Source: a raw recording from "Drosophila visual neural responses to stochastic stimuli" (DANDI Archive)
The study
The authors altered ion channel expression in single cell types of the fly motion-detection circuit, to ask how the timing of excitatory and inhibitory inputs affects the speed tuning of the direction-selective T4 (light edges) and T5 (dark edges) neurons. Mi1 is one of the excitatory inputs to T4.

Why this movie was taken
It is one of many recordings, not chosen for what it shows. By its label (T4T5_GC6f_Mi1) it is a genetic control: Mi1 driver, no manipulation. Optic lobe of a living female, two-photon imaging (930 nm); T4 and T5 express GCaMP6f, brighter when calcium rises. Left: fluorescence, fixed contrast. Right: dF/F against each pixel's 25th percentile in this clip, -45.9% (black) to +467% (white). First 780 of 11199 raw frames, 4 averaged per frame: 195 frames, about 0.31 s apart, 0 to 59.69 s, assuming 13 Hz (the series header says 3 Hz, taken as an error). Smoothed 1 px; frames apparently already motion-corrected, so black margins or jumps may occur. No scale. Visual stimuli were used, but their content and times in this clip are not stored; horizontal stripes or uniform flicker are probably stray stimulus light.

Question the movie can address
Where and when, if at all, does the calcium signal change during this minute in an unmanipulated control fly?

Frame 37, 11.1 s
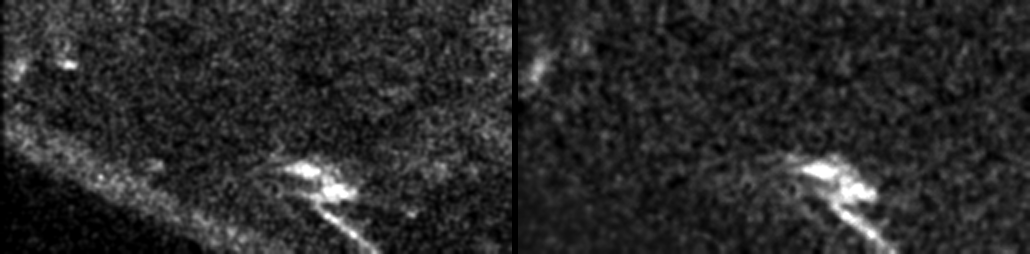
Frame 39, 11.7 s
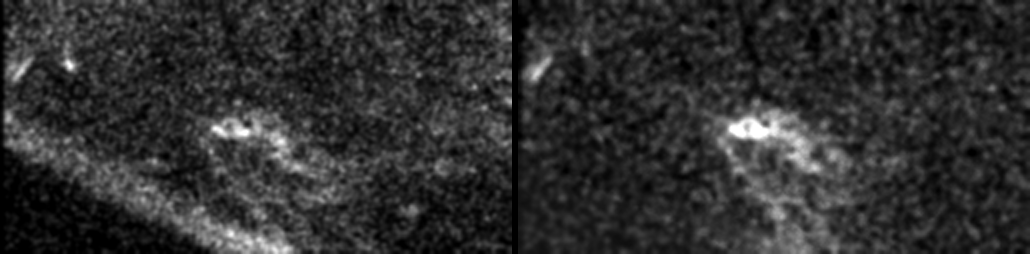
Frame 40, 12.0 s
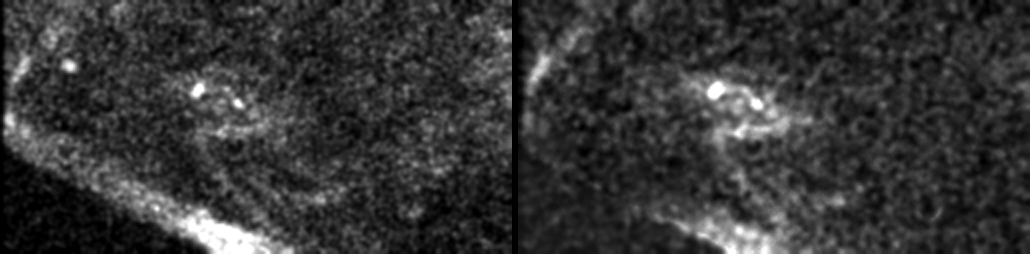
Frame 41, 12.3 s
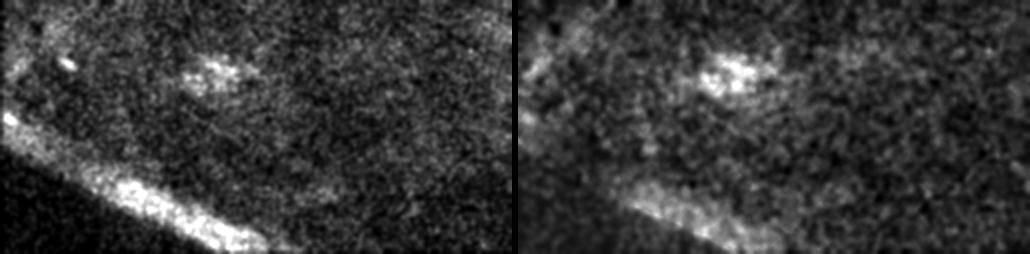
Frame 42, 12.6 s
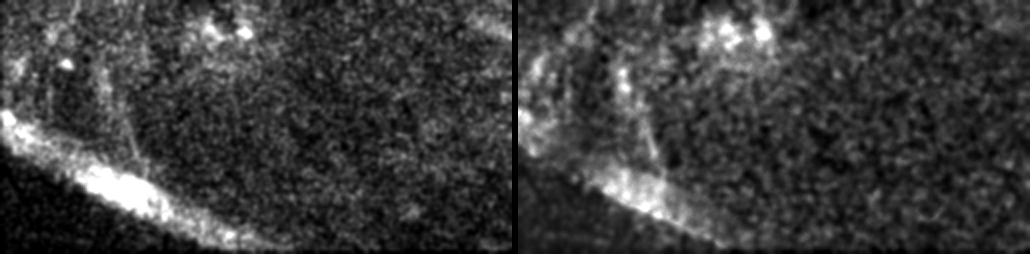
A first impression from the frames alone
The band's far end answers each band-recruiting sweep twice, and the weak-strong order reverses with direction. Seen: in direction A the far end rises weakly and diffusely at 8.9-9.8 s, then its tip exceeds 200% dF/F at 12.6 s. In direction B the tip is strong first (33.8 s), then a weaker far-half rise follows at about 37.2-37.5 s. The two responses are about 3-4 s apart in both cases. The early weak rise returns at 56.6-57.8 s, before the repeat of A. The notes treat the 37 s response as a separate event. Inference: this near mirror image in time suggests two fixed positions in visual space served by the same piece of tissue. The second would lie beyond the near end's position, which a simple retinotopic strip does not predict. Overlapping cells with distant receptive fields, a grazing cut through a curved layer, a reflection of the stimulus, or luminance steps at stimulus onset or reset could each produce it.

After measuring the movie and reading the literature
Motion-detector band's end lights twice per bright sweep
In a living fly, one end of a strip of motion-sensing nerve tissue brightens twice, about four seconds apart, in each of two bright sweeps seen in one minute of recording; why it does so was not settled.

What could not be tested comes first: there are no stimulus times, no receptive-field maps and only one full 48 s cycle, so the cause is open. One test run for the reader's idea also came out partly against it.

The bright band is probably the layer of T4 dendrites and the blobs to its right probably lobula plate terminals (inference from their responses). Stray light indicates light and dark sweeps, and the crossing of activity indicates two opposite directions (inferred).

The double response is real. In both complete light sweeps, 11 of 20 bins at the far end peak twice above 5 SD, against 0 of 19 along the rest, and no bin passes in quiet windows. At a low fixed threshold 10 of 19 other bins pass too, so the feature is graded. The reversal of strength is not general: 4 of the 11 clearly double bins reverse by more than 2 SD, and 2 of 11 when the repeat of the first response is used. At the tip that 'weak' response rises from 0.91 to 2.18 on repetition, and a facing process is weak then strong in both directions. A response to a dark sweep at 47.5 s was overlooked.

The 12.9 and 33.7 s responses behave as one retinotopic sweep run in opposite directions: their times slope oppositely along the far band. The extra 9.5 and 37.5 s responses do not; they are nearly simultaneous, with slopes of the same sign. Their spatial distributions match each other (r=0.70), and the 37.5 s one fills the trough of the 12.9 s sweep (r=-0.94), which favours a second, neighbouring group of processes. But a null respecting smoothness reaches the first match in a quarter of shifts, and the 57.5 s repeat resembles 33.7 s more than 37.5 s. A response to display brightening at a fixed delay remains a serious rival: stray light steps near these times, and both events recur about 24 s later.

A second fly of the same genotype shows two responses at the same times, strong first both times, so the double response has a look-alike in 1 of 5 movies and the reversal in none. The other four are weak negatives.

The nearest work opened maps T4/T5 terminals retinotopically; the column map of M10 and chiasm bundles from several columns make neighbouring distant receptive fields plausible. The source paper could not be opened. What remains is a small, local observation, probably due to how the image plane cuts a retinotopic map or to display brightening.

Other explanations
1. Direction-independent response at fixed delay in both light sweeps, to display brightening or an edge entering or crossing a screen section, added to a normal sweep (about 35%). For: stray light rises in steps near 8.5-13, 33-35 and 36.3-37.5 s, so the reader's own refutation condition is not excluded; far-band mean offsets are 24.2 s (9.5 to 33.6) and 24.6 s (13.0 to 37.6), close to half the 48 s cycle; 9.5, 37.5 and 57.5 s are nearly synchronous along the band; the second fly keeps the same order in both directions; the 57.5 s profile resembles 33.7 s (0.61). Against: 9.5 and 33.7 s profiles unrelated, 12.9 and 37.5 s opposite; 9.5 and 33.6 s times slope oppositely (r=-0.79); the mid band barely shows the extra events.
2. Reflection or a second edge on the display (about 13%). For: would act in any fly. Against: lobula-plate-like patches and mid band show mainly one sweep. Stimulus geometry not stored.
3. One group of cells with two receptive fields (about 4%). Against: complementary profiles; no precedent found.
4. Purely additive stray light, motion or display scaling (about 3%). Against: subtracted, local, transient, small motion.
The dark response at 47.5 s is about 2 s earlier than 37.5 s plus 12 s predicts. It fits none of these simply; T5 fibres or a third position are possible.

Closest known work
Nearest, PMC8769539 (passages read): GCaMP6f in T4/T5 axon terminals, ON and OFF edges in many directions, receptive fields from response timing; retinotopic maps, with subtypes covering overlapping visual regions. Same: cells, indicator, moving edges. Different: single terminals in the lobula plate; no double response at a band end in the passages read.
PMC12488493 (passages read): EM map of T4 dendrites and Mi1 columns in medulla layer M10; column rows not straight. Same: retinotopic T4 dendrite layer. Different: anatomy and H2 electrophysiology.
PMC6797552 (passages read): second optic chiasm; bundles carry T4 cell-body fibres and hold neurons from multiple columns. A possible route for distant receptive fields to lie side by side; no function.
PMC8371135 (opened; search words had no match).
Left as new: only the local double response at this band end, in one fly with a look-alike in a second, cause unsettled.

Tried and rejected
Time sums as proof of mirror symmetry: rejected, since fixed delays fit almost equally. Stray light alone: rejected after subtraction, though a neural response to brightening is not. Block-wise search in six movies: too insensitive, two blocks in the main movie. NMF: one diffuse component carried 9.5, 13.2, 33.5, 37.5, 47.6 and 57.5 s, so it did NOT separate two groups. Spatial maps in the second fly: not discriminating (first-first 0.70, mirror 0.62).

Could the processing have produced it? Averaging 4 frames (0.31 s) cannot make peaks 3.4-4 s apart, but it blurs timing slopes. The 25th-percentile baseline and stray subtraction change amplitudes and ratios, not the number of strong peaks. Smoothing and optical blur can mix neighbouring groups, so 'same tissue' cannot be claimed. The tip lies at the image margin, where motion correction is least reliable. The excerpt holds one full cycle, so order and amplitude are unreplicated except for the first A response, which changed.

